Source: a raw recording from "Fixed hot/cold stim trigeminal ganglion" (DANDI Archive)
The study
The authors use two-photon calcium imaging in larval zebrafish while flowing water is warmed and cooled in a fixed sequence, targeting the trigeminal ganglion (somatosensory neurons of the head); the study description also names the lateral hypothalamus.

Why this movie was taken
It is one of many recordings, with several planes per fish, each with its own run of the sequence. Fish 48, 6 days post fertilisation, nac -/-; Elavl3-H2B:GCaMP6s, plane index 1. The indicator sits in neuronal nuclei and brightens as calcium rises; 'vglut' in the file name may mean a second label. Single grey panel, 0.434 µm per pixel (about 167 µm wide), 0-1073 s, 198 frames, each averaging about 5.4 s, so brief events are blurred. No motion or bleaching correction; sideways or depth shifts can mimic activity. Neighbouring brain and ganglia may be in view; nothing is labelled. Water: about 25 °C at start, 19 by 80 s, 25 by 108 s, 30 by 165 s, peak 33.8 at 229 s, near 32 until 320 s, cooled to 19 by 418 s, 18 at 501 s, 25 by 548 s, 32 from 665 to 734 s, 24 at 875 s, 18-19 from 925 to 973 s, 28.5 at 1024 s, 26 at 1055 s, 31 at end.

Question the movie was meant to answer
How, if at all, does the fluorescence of these neurons change as the water is warmed and cooled?

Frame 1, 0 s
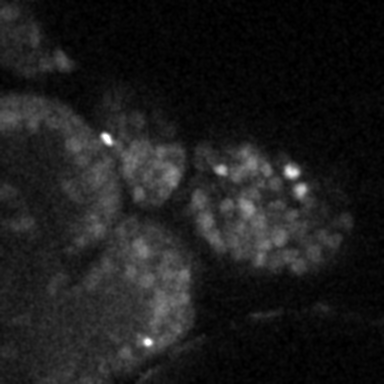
The compact oval cluster of rounded nuclei beside the brain, set off from it by a dark gap, is probably the trigeminal ganglion. The smaller cluster wedged between it and the brain may be another part of it or a neighbouring ganglion, and the larger masses with cell-rich rims around darker, probably neuropil-filled interiors are brain.

In larval zebrafish, trigeminal neurons send free endings into the head skin and central axons into the hindbrain. Thermally gated channels depolarise the endings; TRPV1 mediates zebrafish heat behaviour at about 28-35 °C [PMC8857925]. The resulting spikes open voltage-gated calcium channels in the soma, and calcium spreads into the nucleus, where H2B:GCaMP6s reports it slowly. The experiment asks which neurons follow warming, cooling, rate of change or absolute temperature.

At about 25 °C, before the first cooling, most ganglion nuclei are dim but resolvable, as expected if baseline calcium is low. Two nuclei on the ganglion's outer margin are far brighter, and one near its upper edge and a few inside are moderately so. They could be tonically active at this temperature, but strong expression, poor cell health or a second label would look the same; only their behaviour across the sequence can tell. The two compact, intense spots on the brain's edge are even less certain as active neurons.

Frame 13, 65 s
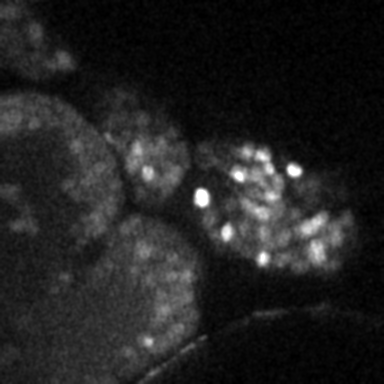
Trigeminal neurons are being recruited as the water cools toward 19 °C, first a few at a time and then many at once. A group near the ganglion's upper edge brightens patchily from 11 s. A lower neuron on the brain-facing margin instead fires in separate episodes: it flares at 27 s, is nearly dark by 38 s, when a lower-margin nucleus of the smaller cluster brightens, and is intense at 49-54 s. Between 60 and 65 s, near 21 °C, calcium jumps in a very bright neuron higher on that margin, in a chain through the centre to the lower margin and in several at the far end, and the lower neuron fires again.

The brain rims barely change and their outlines hold across that last step, so a large focal shift is an unlikely cause. The timing suits cold-sensitive endings crossing different thresholds, but a touch or movement driving mechanosensory neurons could also produce the sudden burst; repetition at later coolings would separate them. Teleosts lack TRPM8, whereas zebrafish TRPA1 can be gated by both cold and heat [PMC8857925], so the cold transducer is uncertain.

Several nuclei in the smaller cluster also brighten in the burst. One outer-margin nucleus stays bright, while the other fades by 11 s, as do the brain-edge spots. The brain's nuclear pattern changes over the same frames, so an early shift in plane is the likelier reason.

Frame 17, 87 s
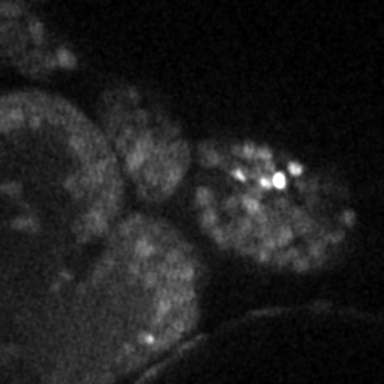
The ganglion's response separates into a brief burst and a more persistent one. The neurons that fired together at 65 s, along the brain-facing and lower margins and at the far end, lose most of their signal by 71 s and are near baseline by 76-82 s, while the water is still reaching its 19 °C minimum. The bright nucleus in the smaller cluster fades with them. Spiking probably stopped soon after 65 s, leaving calcium to be cleared. This weakens my threshold-crossing reading: a touch or movement, or a rapidly adapting cold response, fits better.

The upper-edge group instead stays bright through the minimum and dims by 87 s, as rewarming begins, which suits sustained cold drive. One neuron there climbs from 71 s to become the brightest at 87 s, joined by a neighbour from 76 s. Their rise starts before rewarming, so a low cold threshold is plausible, with slow nuclear calcium or indicator kinetics perhaps delaying the peak. The outer-margin nucleus also eases, so its signal is not entirely fixed. The brain rims stay stable.

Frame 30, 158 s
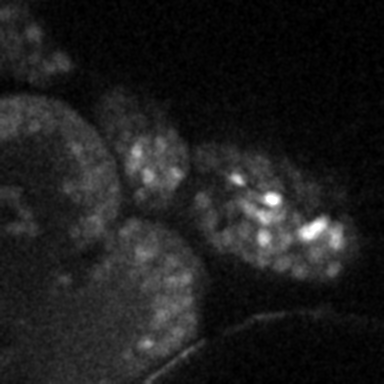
The cold-driven activity switches off as the water rewarms, and a different set of trigeminal neurons fires during heating. The upper-edge group loses most of its calcium signal between 87 and 109 s, its brightest pair last, and is near baseline by 120 s at about 25 °C, supporting sustained cold drive in these cells. The outer-margin nucleus fades too, so fixed expression or a second label no longer explains its brightness well. A central nucleus stays moderately bright throughout, probably a high baseline. The smaller cluster's lower-margin nucleus flares alone at 98 s.

The ganglion stays quiet from then until 153 s. At 158 s, near 29 °C, calcium jumps in neurons at its centre and far end, one nearer the brain, and several nuclei of the smaller cluster. Heat-sensitive endings crossing threshold, perhaps through TRPV1, would fit. However, the lower-ganglion cells are largely those that fired together at 65 s, when the water was near 21 °C and cooling, so heat cannot be their only drive. Movement exciting mechanosensory neurons is the simpler shared cause, helped by the brain pattern shifting slightly in the same frame. Activity that persists toward 33.8 °C would favour heat.

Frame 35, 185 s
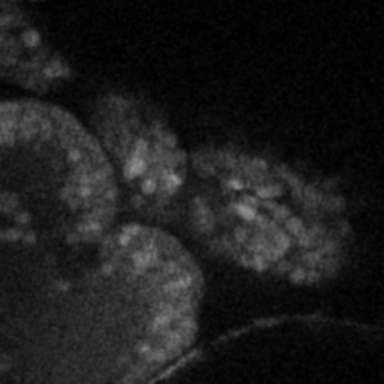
The trigeminal burst seen at 158 s ends although the water keeps warming, from about 29 to 30.6 °C at 175 s, before easing to 30 °C. The central and far-end neurons lose much of their signal by 163 s and are close to baseline by 169 s, so spiking probably stopped soon after the burst and calcium was cleared. This weakens sustained heat drive through TRPV1-like channels as the explanation. Like the 65 s event, it better fits touch or movement exciting mechanosensory endings, though a rapidly adapting response to warming remains possible.

The central nucleus with the high baseline stays moderately bright, and no large group of ganglion neurons yet tracks the temperature. In the smaller cluster, a nucleus on the ganglion-facing edge remains bright, while one near its lower margin fades and reappears at 180 s. This could be renewed activity, but the tissue has drifted again and nuclear patterns have changed, so some gains and losses may come from a new focal plane.

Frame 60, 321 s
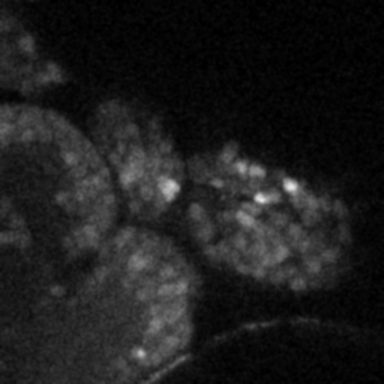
The ganglion fires repeated brief bursts through the warmest part of the sequence. At 212 s, with the water rising through 32 °C, calcium jumps together in central, lower-margin and far-end neurons, with nuclei of the smaller cluster, and is mostly cleared by 218 s. Many of the same cells fire again at 223 s, just before the 33.8 °C peak, and more weakly at 283 and 300 s on the nearly steady plateau. These are largely the cells of the 65 and 158 s bursts. They go quiet between bursts while the heat persists, so sustained heat drive does not fit. Heat may still make movements, and hence mechanosensory firing, more frequent.

Upper-edge cells behave differently. A pair brightens at 191-196 s as the water dips from 30.6 to 29.2 °C, hinting at sensitivity to a small temperature drop. Another is bright at 245 s, after the peak, and again at 300 s. An outer-margin neuron rises at 283 s and stays bright, and an interior neuron lights up by 321 s. The slow decline from the peak may excite them, but their identity is unproven.

The smaller cluster's ganglion-facing nucleus strengthens from about 207 s and stays bright, making it a candidate for sustained warm drive. However, the tissue drifts by a few micrometres as the water warms, so a better-focused plane could contribute.

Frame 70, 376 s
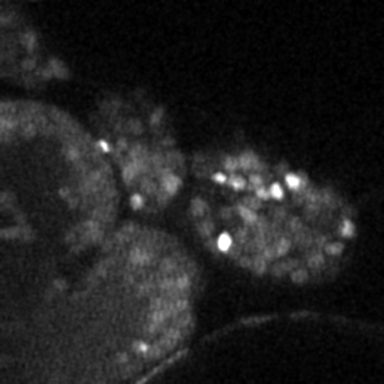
Cooling from the 32 °C plateau again recruits the ganglion's upper-edge neurons, strengthening the case for cold drive there. The outer-margin neuron strengthens by 332 s and stays bright. Upper-edge neighbours build by 349 s and are intense at 359-365 s; by 376 s one has faded sharply while others persist. They start firing near 29-30 °C, well above the 25 °C at which the first cooling began, suggesting sensitivity to temperature drop or an adapting threshold rather than one fixed temperature. A far-end neuron builds more slowly.

A lower neuron on the brain-facing margin behaves differently, firing in three episodes: calcium jumps at 338 s, again at 349-354 s, and highest at 370-376 s, decaying between. A lower-margin nucleus in the smaller cluster follows all three, suggesting shared transient input, perhaps touch or movement. The cluster's ganglion-facing nucleus dims from about 365 s with cooling, supporting warm drive, although the tissue also shifts with temperature.

A brain-edge spot reappears by 359 s and nuclear patterns shift, so focal drift may contribute to some changes.

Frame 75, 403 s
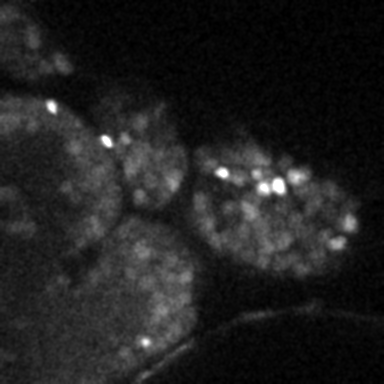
The upper-edge trigeminal neurons keep firing as cooling continues, probably from about 25 to 21 °C, but their responses diverge. The brightest pair stays intense, one member having built up until about 387 s, and the neuron nearest the brain also persists, as expected for sustained cold drive. Its neighbour peaks around 381-387 s and fades by 403 s, while the outer-margin neuron dims from 376 s although cooling continues. These two may adapt or prefer an intermediate range. A second far-end neuron builds from 392 s, perhaps a later-recruited cold cell.

The lower brain-facing neuron stays bright until 387 s, then is lost by 398 s, outlasting the smaller cluster's lower-margin nucleus, which has already faded by 381 s; this weakens the idea of shared input. Its loss is faster than its earlier decay, and a second brain-edge spot appears at 398 s as the tissue shifts by about 2 µm, so a plane change may contribute to both.

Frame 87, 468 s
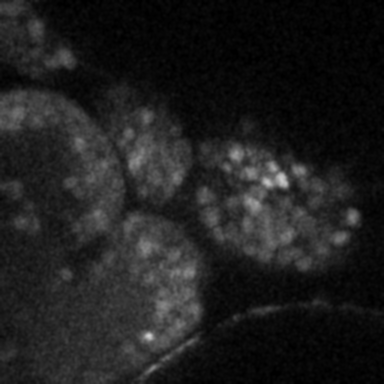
The upper-edge trigeminal neurons gradually lose their drive although the water stays cold, near 19 °C from 418 s. The neuron nearest the brain fades between 414 and 447 s. The bright pair holds longer, its stronger member intense until 458 s, then dims clearly by 468 s. This revises my "sustained cold drive": these cells look like slowly adapting cold responders, firing best during the temperature drop and for tens of seconds after it, perhaps as their transduction channels or spiking adapt. Nuclear patterns at the upper edge have changed, so focal drift may exaggerate the late loss. The two far-end neurons also lose roughly half their signal between 414 and 468 s, so they seem to adapt too.

Brief events continue at nearly steady temperature. The smaller cluster's lower-margin nucleus jumps at 408 s and decays, the lower brain-facing trigeminal neuron is intense from 419 to 441 s and mostly cleared by 452 s, and the outer-margin neuron flares at 430-441 s. Their staggered timing points to separate mechanical or spontaneous activity rather than one shared input.

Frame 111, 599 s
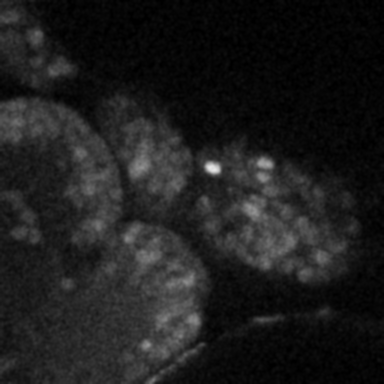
The ganglion passes from adapting cold-driven activity into sparse, separately timed firing after rewarming. Upper-edge neurons keep dimming through 490 s while the water remains near 18 °C, supporting slow adaptation. From 506 s, as rewarming begins, a few there flare intensely, joined at 512 s by the lower brain-facing neuron. Touch, movement or a rewarming transient could drive this. The far-end pair also dims between 490 and 512 s, consistent with losing cold drive.

By 534 s the ganglion is nearly quiet, after less than 1 µm of sideways movement, so loss of cold drive probably explains most of this. Nuclear patterns change, however, and the tissue moves almost 3 µm more by 599 s. One upper-edge nucleus brightens at 545 s and two light up by 577 s, dimming by 599 s. They need not be the earlier cold cells. A neuron at the ganglion's upper brain-facing corner, faint at 577 s, jumps to become the brightest at 599 s. The water is almost steady at 25 °C from 548 s, so these cells are not responding to an ongoing temperature change and may be firing spontaneously or to touch.

The lower brain-facing position flares again at 577-583 s; if it is the same neuron, firing across such different temperatures argues for mechanical or spontaneous drive.

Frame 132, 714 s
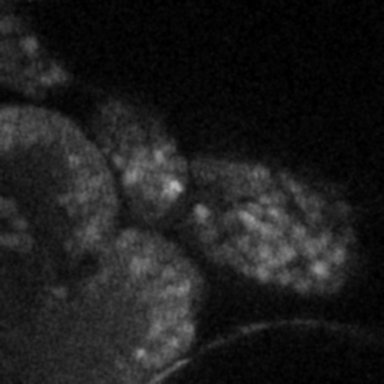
During this second heating, the ganglion fires one brief burst, while a few cells brighten more steadily as the water reaches about 32 °C. The upper-corner neuron and its two upper-edge companions are dim by 621 s, before heating resumes near 630 s, so their firing belongs to the steady 25 °C period. The lower brain-facing nucleus is active alone at 632 s, just as heating resumes. At 654 s, near 30 °C, calcium jumps in neurons at the centre and far end and in one on the outer margin. Most are nearly cleared by 659-665 s, although the outer-margin neuron stays bright to 665 s.

The central and far-end cells are largely those of the earlier bursts. Two of those bursts also accompanied rapid heating, at 158 and 212 s, but others came during cooling at 65 s and on the steady plateau at 283 and 300 s. A rapidly adapting heat response may contribute, yet movement exciting mechanosensory cells covers all of them.

From 675 to 714 s, a nucleus on the smaller cluster's ganglion-facing edge and a far-end trigeminal neuron strengthen on the plateau. If the former is the earlier candidate, its return supports warm drive. A brain-facing trigeminal neuron brightens only by 714 s. A drift of about 2 µm since 599 s, as the water warmed, could contribute to the gradual changes.

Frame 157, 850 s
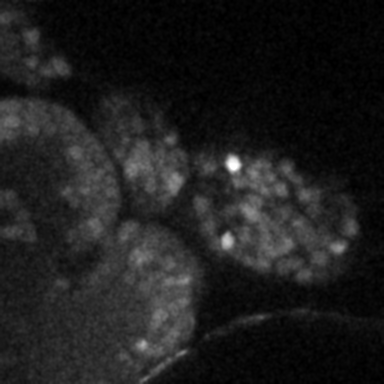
Cooling from the second warm plateau recruits the upper-edge trigeminal group a third time, after two more ganglion bursts. Central and far-end neurons fire together at 719 s, with the water steady at 32 °C, and again at 746 s, as it first cools through 31 °C. Each burst is almost gone one frame later. They are largely the cells of the earlier bursts, and steady warmth or cooling serves as well as heating, so movement or touch gains support.

Two upper-edge cells flash at 741 s as the plateau ends. The main group is faint at 757 s and several members are strong by 784-790 s, near 28 °C. Starting this warm again points to sensitivity to a temperature drop rather than a fixed cold threshold. Most cells peak by 800 s, one lasts to 828 s, and all are near baseline by 850 s. Cooling slows after 812 s from about 6 to 1.5 °C per minute, so the fade fits weaker rate-dependent drive as well as adaptation. A separate neighbour, briefly raised at 817-822 s, is intense by 850 s, perhaps a later-recruited cold cell.

The far-end pair brightens by 822 s, fitting its earlier cold response. The lower brain-facing neuron flares at 806 and 850 s with a gap between, as in mechanical or spontaneous firing. The smaller cluster's ganglion-facing nucleus dims gradually after about 790 s, supporting warm drive, though a 2-3 µm drift could exaggerate some changes.

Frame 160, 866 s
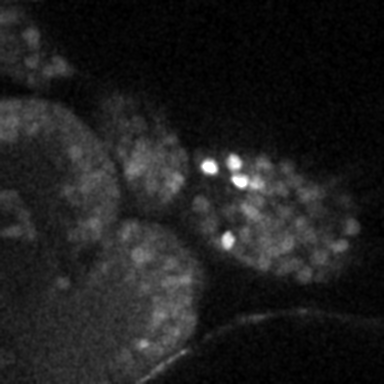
Cooling now drives a second wave of upper-edge trigeminal neurons, as the water nears 24 °C. The cell that was intense at 850 s dims by 861 s but stays bright. Its neighbour just inside the ganglion rises from 855 s and is intense by 861 s, and the corner neuron nearest the brain, only modestly raised at 855-861 s, jumps at 866 s as a fourth cell begins to brighten. Surrounding nuclei and the brain hold their pattern, so a focal shift is unlikely to explain these rises.

This qualifies my suggestion of adaptation: the group is not simply exhausted, and because cooling is slow here, at about 1.5 °C per minute, staggered cold thresholds now look plausible alongside sensitivity to temperature drop. Spontaneous firing is also possible, since the corner neuron, if it is the one that fired at 599 s, can be active at a steady 25 °C.

The lower brain-facing neuron dips at 855 s, then brightens to 866 s, probably through renewed spiking. The far-end cell eases slightly, so the recruitment is local rather than ganglion-wide.

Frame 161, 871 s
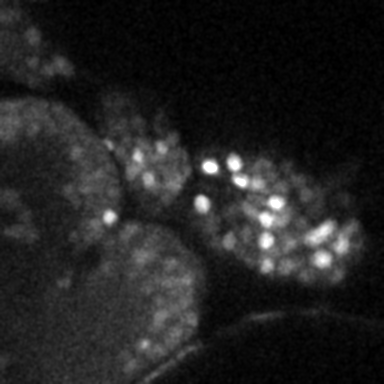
Many trigeminal neurons fire almost together as the water nears 24 °C, on top of the local upper-edge activity. Between 866 and 871 s, calcium jumps in a chain of neurons through the ganglion's centre to its lower margin, in several at the far end, in one on the brain-facing margin and in at least three nuclei of the smaller cluster. The upper-edge neurons are intense in this frame as they were just before it, consistent with separate drive.

Largely the same cells fired during cooling at 65 and 746 s, during heating at 158, 212, 223 and 654 s, and on the warm plateaus at 283, 300 and 719 s. Such recurrence across temperatures does not fit a heat response, even a rapidly adapting one, and favours touch or movement exciting mechanosensory endings.

The lower brain-facing neuron loses most of its signal in one step and a brain-edge spot appears, while the brain's nuclear pattern is briefly disturbed. A small depth shift, perhaps from the fish moving, probably contributes, although earlier flares in this neuron also cleared within a frame or two. The steady upper-edge nuclei make such a shift unlikely to explain the whole burst.

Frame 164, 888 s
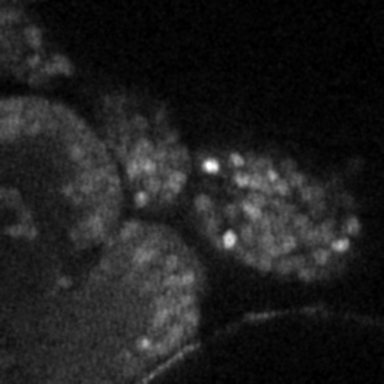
The ganglion-wide burst collapses while the water keeps cooling, to about 23 °C, leaving one strongly active upper-edge trigeminal neuron. The central chain and smaller-cluster nuclei dim by 877 s. A central neuron and the far-end group last one frame longer, and nearly all are close to baseline by 882-888 s, as if spiking stopped soon after 871 s. A burst this short during continued cooling again fits touch or movement better than steady cold drive.

The upper-edge cells now diverge: the corner neuron stays intense and eases only slightly by 888 s, but its neighbours fall sharply by 877 s. They may have adapted, or a depth shift may have exaggerated the loss, since the brain-edge spot vanishes too. One far-end neuron stays moderately bright.

At 888 s the lower brain-facing neuron and the smaller cluster's lower-margin nucleus brighten together, reviving the possibility of shared transient input, though a shift in plane could reveal both.

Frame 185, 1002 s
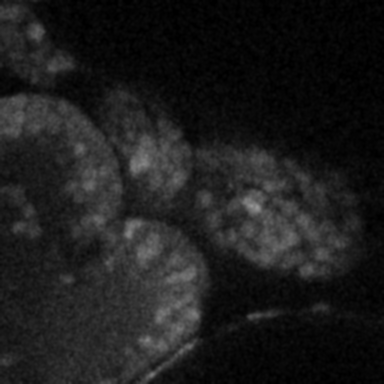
Cooling to 18-19 °C drives the upper-edge trigeminal group once more, and its cells again lose drive during the cold hold. The corner neuron is already quiet by 904 s, when a neighbour just inside is intense; by 926 s, after cooling has quickened to about 6 °C per minute, at least four cells there and the far-end pair are bright. Neighbours that had faded at 877 s can therefore still be recruited by faster, deeper cooling. Most ease by 948-964 s at steady cold, supporting slow adaptation, while another upper-edge cell builds to 958-964 s, so the responders are not uniform.

From 964-969 s, while the water is still at its 18.3 °C minimum, the lower brain-facing neuron and then an outer upper-edge neuron re-flare, and both stay bright to 980 s. Their rise precedes rewarming, so movement, touch or spontaneous firing fits better than a rewarming response. The smaller cluster's lower-margin nucleus had faded by 904 s while the brain-facing neuron was strong, weakening shared input, although it flashes at 986 s.

By 1002 s, near 26 °C, the ganglion is quiet except for the central high-baseline nucleus. Loss of cold drive fits, but changed nuclear patterns, even in the brain, suggest a new plane that exaggerates it.

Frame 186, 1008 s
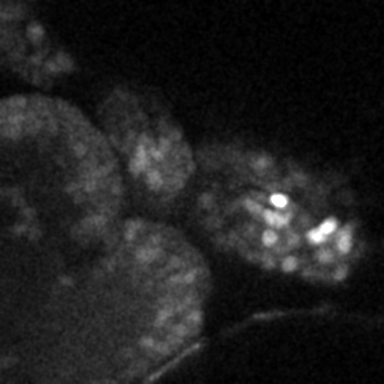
Many trigeminal neurons fire together as the water rewarms quickly, at about 27.5 °C. In one frame, calcium jumps most in a central neuron and an adjoining far-end pair, and less in other neurons at the centre, far end and lower margin. The upper-edge cold-responsive group stays mostly dim, so this burst is separate from the cold drive.

The same central and far-end cells fired during earlier heating, near 29, 30, 32 and 33.6 °C, but also on the steady warm plateaus and during cooling at 65, 746 and 871 s, so a single heat threshold does not fit. Touch or movement exciting mechanosensory endings remains the simplest explanation, and the brain's pattern is disturbed in this frame as in many earlier bursts. A rapidly adapting response to warming could contribute. The smaller cluster joins only modestly, its nuclei rising less than at 65 or 871 s.

The central high-baseline nucleus dims and brain nuclei change pattern, suggesting another depth shift. That could alter which cells are visible, but the intense central and far-end signals most likely include real firing.

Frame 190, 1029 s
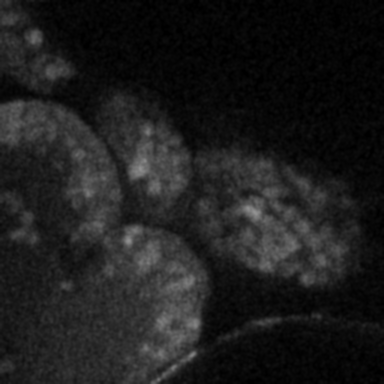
The trigeminal burst is over within about 10 s, while the water warms to 28.5 °C at 1024 s before turning down slightly. Neurons in the lower ganglion are already near baseline at 1013 s. The central neuron and far-end pair, which had the strongest calcium signals, are dimmer but still bright then, and are gone by 1019 s. Spiking probably stopped soon after 1008 s, with the largest calcium loads taking longest to clear. A small tissue shift accompanies the last drop, so a change of plane may exaggerate it.

This brevity matches all the earlier bursts. It again fits touch or movement better than sustained heat drive, without excluding rapid adaptation to warming.

The upper-edge group stays quiet to 1029 s, as expected without substantial cooling. The central high-baseline nucleus recovers moderately, so its earlier dimming was probably focal. One smaller-cluster nucleus brightens modestly by 1024 s and eases; the cluster shows no clear sustained warm response yet.

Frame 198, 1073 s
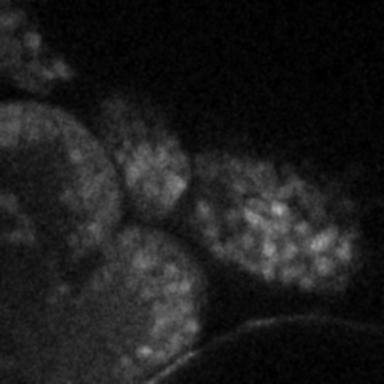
The small reversal in water temperature, from about 28.5 to 26 °C, seems to drive one upper-edge trigeminal neuron. It is dim at 1035 s, bright from 1046 to 1057 s, eases by 1068 s as the water rewarms and is near baseline by 1073 s. Its position matches a cell that brightened in the main coolings, which supports sensitivity to a temperature drop, even at warm temperatures. A lower far-end neuron instead flares at 1035 and 1051 s with a dip between, and the lower brain-facing neuron is moderately bright only at 1057 s, as in mechanical or spontaneous firing.

At 1073 s, near 31 °C, calcium jumps together in central, far-end and lower-margin neurons, largely the earlier burst cells. This is another burst during rapid heating, but they also fired during cooling and at steady warmth, so movement or touch remains at least as likely as heat; the recording ends before its duration can be judged. The smaller cluster's ganglion-facing nucleus already brightens by 1068 s, modestly supporting warm drive, though changing nuclear patterns there and in the brain suggest focal drift.

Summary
Trigeminal neurons detect temperature and touch through free endings in the head skin. Their spikes raise somatic calcium, which H2B:GCaMP6s reports slowly from the nucleus. In this fish, most ganglion nuclei stayed dim between events. An upper-edge group fired as the water cooled (11-87 s), fell quiet on rewarming, and was recruited again by the coolings after 320 s and 734 s. It dimmed during the cold holds (447-490 s, 948-964 s), which suggests slow adaptation. Individual members differed in timing.

Neurons at the ganglion's centre and far end instead fired together in twelve brief bursts, at 65, 158, 212, 223, 283, 300, 654, 719, 746, 871, 1008 and 1073 s. Largely the same cells took part each time. The bursts came during heating, on the warm plateaus and during cooling, and those followed to their end mostly faded within about 5-20 s, as expected if touch or movement excited mechanosensory cells. A lower brain-facing neuron flared repeatedly at unrelated temperatures. In the smaller cluster, a ganglion-facing nucleus was brightest on or near warm phases (about 207-360 s, 675-830 s) and dimmed with cooling.

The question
The movie answers partly. Cooling is the best-supported drive: upper-edge neurons brightened in all three main coolings (11-87, 332-458, 757-964 s), a pair did so during the dip to 29.2 °C at 191-196 s, and one during the small drop at 1046-1057 s. In another fish of the dataset given a similar sequence, cells along the corresponding edge also brightened in each main cooling.

No population followed absolute heat. The ganglion burst repeatedly through the warm phases, with ten of twelve bursts above 27 °C, a range occupied for about 40% of the recording, but it fell silent between them. Warmth may make bursts more likely, for example by provoking movement. Bursts at 65 and 871 s came at 21-24 °C during cooling, so heat is not required. In the other fish, a ganglion-wide burst came at a steady 25 °C (594 s). Sustained warm drive is modestly supported in one smaller-cluster nucleus.

The tissue moved by up to about 6 µm in step with temperature, lagging it by about 20 s. Slow temperature-like changes, including that nucleus, could therefore partly reflect a moving plane. The much larger, separately timed upper-edge rises are harder to explain that way.

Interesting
1. Upper-edge neurons began firing near 28-30 °C after both warm plateaus, above the initial 25 °C, and faded in steady cold or when cooling slowed (812-850 s). They may encode a temperature drop relative to an adapted baseline, although a second wave at 850-866 s came during slow cooling. Confidence is moderate. Equal steps from different starting temperatures, at varied rates and with volumetric imaging, would test this.

2. The bursts recruited central and far-end neurons while the upper-edge group often stayed out (212, 1008, 1073 s). Mechanosensory and cold-responsive cells may occupy different parts of the ganglion, perhaps following the skin they innervate. The brain's pattern was briefly disturbed in most burst frames, hinting at movement. Confidence is moderate for the separation, lower for its cause. Tail tracking, controlled touch at constant temperature and subtype labels would test this.

3. An upper-edge neuron flared with the lower brain-facing neuron near the end of both deep-cold holds (506-512, 969-980 s). The second flare began before rewarming, so a response to the onset of warming is doubtful and movement, a flow artefact or spontaneous firing may suffice. Confidence is low, with only two events. Repeated small warming steps from cold, against flow-matched controls without a temperature change, would test it.

